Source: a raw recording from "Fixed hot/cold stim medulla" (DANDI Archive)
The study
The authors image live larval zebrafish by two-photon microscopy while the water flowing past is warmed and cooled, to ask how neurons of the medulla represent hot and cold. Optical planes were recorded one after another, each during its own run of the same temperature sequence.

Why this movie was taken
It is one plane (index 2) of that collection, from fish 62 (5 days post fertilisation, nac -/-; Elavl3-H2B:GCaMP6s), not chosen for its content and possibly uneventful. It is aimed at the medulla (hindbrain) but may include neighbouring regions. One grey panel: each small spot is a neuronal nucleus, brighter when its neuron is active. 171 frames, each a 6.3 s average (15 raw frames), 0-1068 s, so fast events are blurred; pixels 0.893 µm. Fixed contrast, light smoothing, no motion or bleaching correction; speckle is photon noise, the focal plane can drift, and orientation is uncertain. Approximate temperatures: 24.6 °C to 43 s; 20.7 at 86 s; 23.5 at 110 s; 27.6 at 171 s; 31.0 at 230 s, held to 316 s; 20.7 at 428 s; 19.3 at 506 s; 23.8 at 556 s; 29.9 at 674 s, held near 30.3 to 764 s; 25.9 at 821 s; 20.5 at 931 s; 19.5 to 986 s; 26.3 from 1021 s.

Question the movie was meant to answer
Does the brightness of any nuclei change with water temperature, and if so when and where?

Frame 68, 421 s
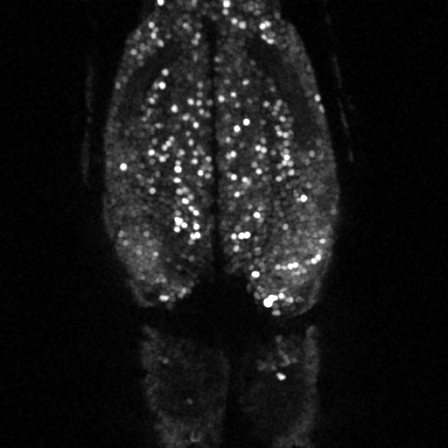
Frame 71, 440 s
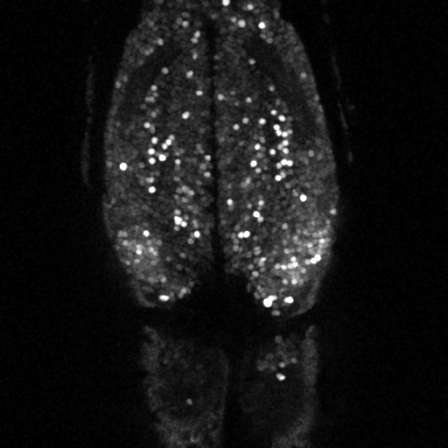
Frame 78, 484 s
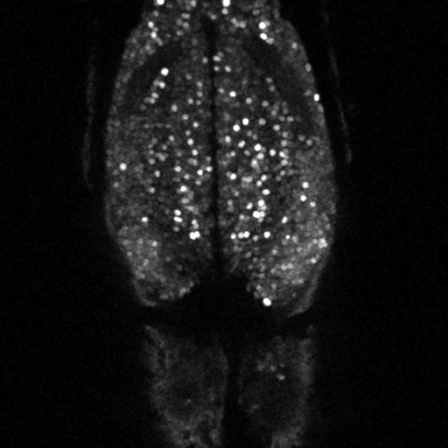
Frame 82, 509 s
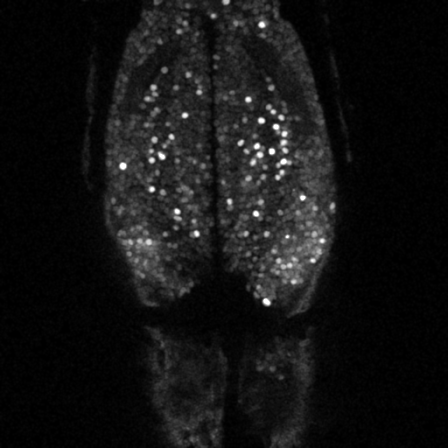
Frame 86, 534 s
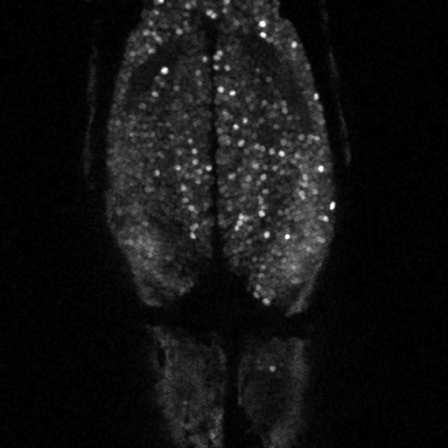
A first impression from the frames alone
Bilateral cold neurons hold through the cold and shut off at the turn to warming, in colder water than switched them on. Seen: the same few nuclei are bright at 396-502 s and at about 911-980 s, with scattered burst cells rising and falling around them. They collapse by 515-521 s and by 993 s, when the water has warmed only to about 20-21 °C. They were recruited at about 22-24 °C while cooling. The first cooling gives a smaller version (57-94 s, faded by 101-106 s). Inference: level and direction of temperature are combined (cold gated by not-warming), or a latched cold state is reset by warming. Because nuclear calcium outlasts spiking, the first dimming at 509 and 986 s implies that firing stopped at or very near the turn, so timing relative to the true skin temperature matters.

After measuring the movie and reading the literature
Cold-active fish hindbrain neurons quieten soon after rewarming
In one larval zebrafish, 27 hindbrain spots on both sides of the midline switch on as the water cools to about 22-23 °C, stay on through the cold and lose half their signal within about 9-12 s of rewarming at about 20 °C, but whether this reflects sensitivity to warming or only a temperature log that runs 10-15 s late cannot be settled here.

Three tests would settle this and cannot be run here: temperature at the fish, ramps of different speed, and holds at 20 °C reached from both sides. The timing test that could be run leaves the cause undecided.

What is seen is sound. In fish 62, 83 of 528 nuclear regions are on through both long colds and off afterwards, against 0-5 when traces are time-shifted. Of these, 27 are recruited late, 15 left and 12 right, mostly paramedian. They pass half-maximum at 22.9 and 22.3 °C on cooling and 20.3 and 20.1 °C on rewarming, about 12 and 9 s after the recorded turn. The gap is positive in 23 of 27 and 24 of 26, but in only 11 of 18 at the first cooling, where it is not secure. My first rule favoured a gap; a fairer rule leaves 1.2 °C (34 of 43) and 2.2 °C (38 of 42).

Averaging and indicator decay do not produce it if the temperature log is correct: simulated level-only cells give gaps of -1.0 to -1.8 °C. The excerpt is one optical plane, so focus matters, but half of the decline at 506-521 s and the dimming at 986 s precede the loss of sharpness. Burst cells are a separate group.

The meaning is less firm. On the group mean a rate term raises the fit from 0.75 to 0.91. Per region it wins in 19 of 27, with small gains, and adaptation does equally well. If the fish leads the log by 10-15 s the rate term wins in only 2-10 of 27, and the raw gap vanishes. The image shift, an independent clock, follows the log rather than leading it, but its own lag is unknown. A 10 s lead gives simulated gaps of 0.5-0.9 °C, enough for the smaller gaps and not for those of 2 °C.

Three of three further planes of fish 62 repeat the long-cooling gaps. Fish 89 shows no clear raw gap, though its long coolings lie above the level-only simulation; rate wins in 23-24 of 57. Fish 90 loses focus. The claim therefore covers one animal.

Mammalian cold receptors already combine steady cold firing with silencing on warming, and their hysteresis has been modelled (PMC4591370; also PMC7272120). Inheritance by hindbrain cells is the simplest reading, an inference. What is left as new is the place and species. A latched cold state is not required. The record holds no results.

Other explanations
1. Temperature level alone with a log 10-15 s late, about 35 %. For: main 15 s shift R2 0.85, held-out 0.94; raw gap 0.6/-0.1 °C at 10 s and negative at 15 s; per-ROI fits then gain nothing from a rate term; simulated level-only cells with a 10 s lead give positive gaps of 0.5-0.9 °C, matching plane 11 third cooling (0.5) and the first cooling in main. Against: with a 10 s lead the simulated gap is still below 2.2 °C seen in main third cooling; image-shift clock, whose own mechanical lag is unknown. A 15 s lead was not simulated.
2. Adaptation/time since onset. For: fits as well as rate, and a second cold cluster decays within the hold. Against as sole cause: sustained ROIs fall near the turn after holds of about 80 and 50 s.
3. Focus drift at the turns, about 7 % as main cause: decline starts before sharpness drops, controls fall little, same ROIs return.
4. Swim-linked activity ending, about 3 %: bursts recur at 528-534 s without the cold cells; swimming itself was not recorded in the movie.
5. Latch, or a central warming gate beyond receptor properties, about 5 %: not excluded, not required.

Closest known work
Nearest: PMC4591370 (opened, passages): cold thermoreceptor endings have a static cold response, fire more on cooling and fall silent on warming; a caption is titled 'Mechanism of hysteresis in the response to cold', explained by slow TRPM8 desensitisation. Same: cold level, silencing on rewarming, hysteresis. Differs: mouse cornea endings and a model. Left as new: only the place and species, zebrafish hindbrain.
PMC7272120 (opened, passages): mouse C-fibres with cool-driven ongoing firing that warming suppresses. Differs: periphery, mammal.
PMC12151342 (opened, passages): larval zebrafish swim initiation depends on the temperature derivative; mixed thermosensory-motor neurons. Differs: behaviour and model predictions, no cold cells in the passages read.
PMC4843090 (abstract only): insect receptors excited by cooling, inhibited by warming.
PMC13171105 (abstract only): mouse cold-selective lamina I projection neurons.

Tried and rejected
- Level-only cells with calcium decay, averaging, noise and the selection rule, log correct: rejected for the long coolings of fish 62. With a 10 s lead: not rejected for the smaller gaps.
- Rate-only model: fails in main.
- Focus loss, motor bursts and chance selection as main causes: rejected.
- Broad set including ROIs recruited at 25-28 °C inflates the second-cooling gap to 4.6-5.6 °C in three fish-62 planes: not used.
- First strict rule favours a gap: relaxed in a check, second-cooling gap falls to 1.2 °C in main.
- Group-mean fits looked stronger than per-ROI fits: the per-ROI counts are now given.
- Not run or incomplete: fish 89 timed out in a check and was redone; the printout of a check is cut before fish 89 with 10 s lead; full frame rate, 3D motion correction, ramp-rate and hold tests need data not available here.

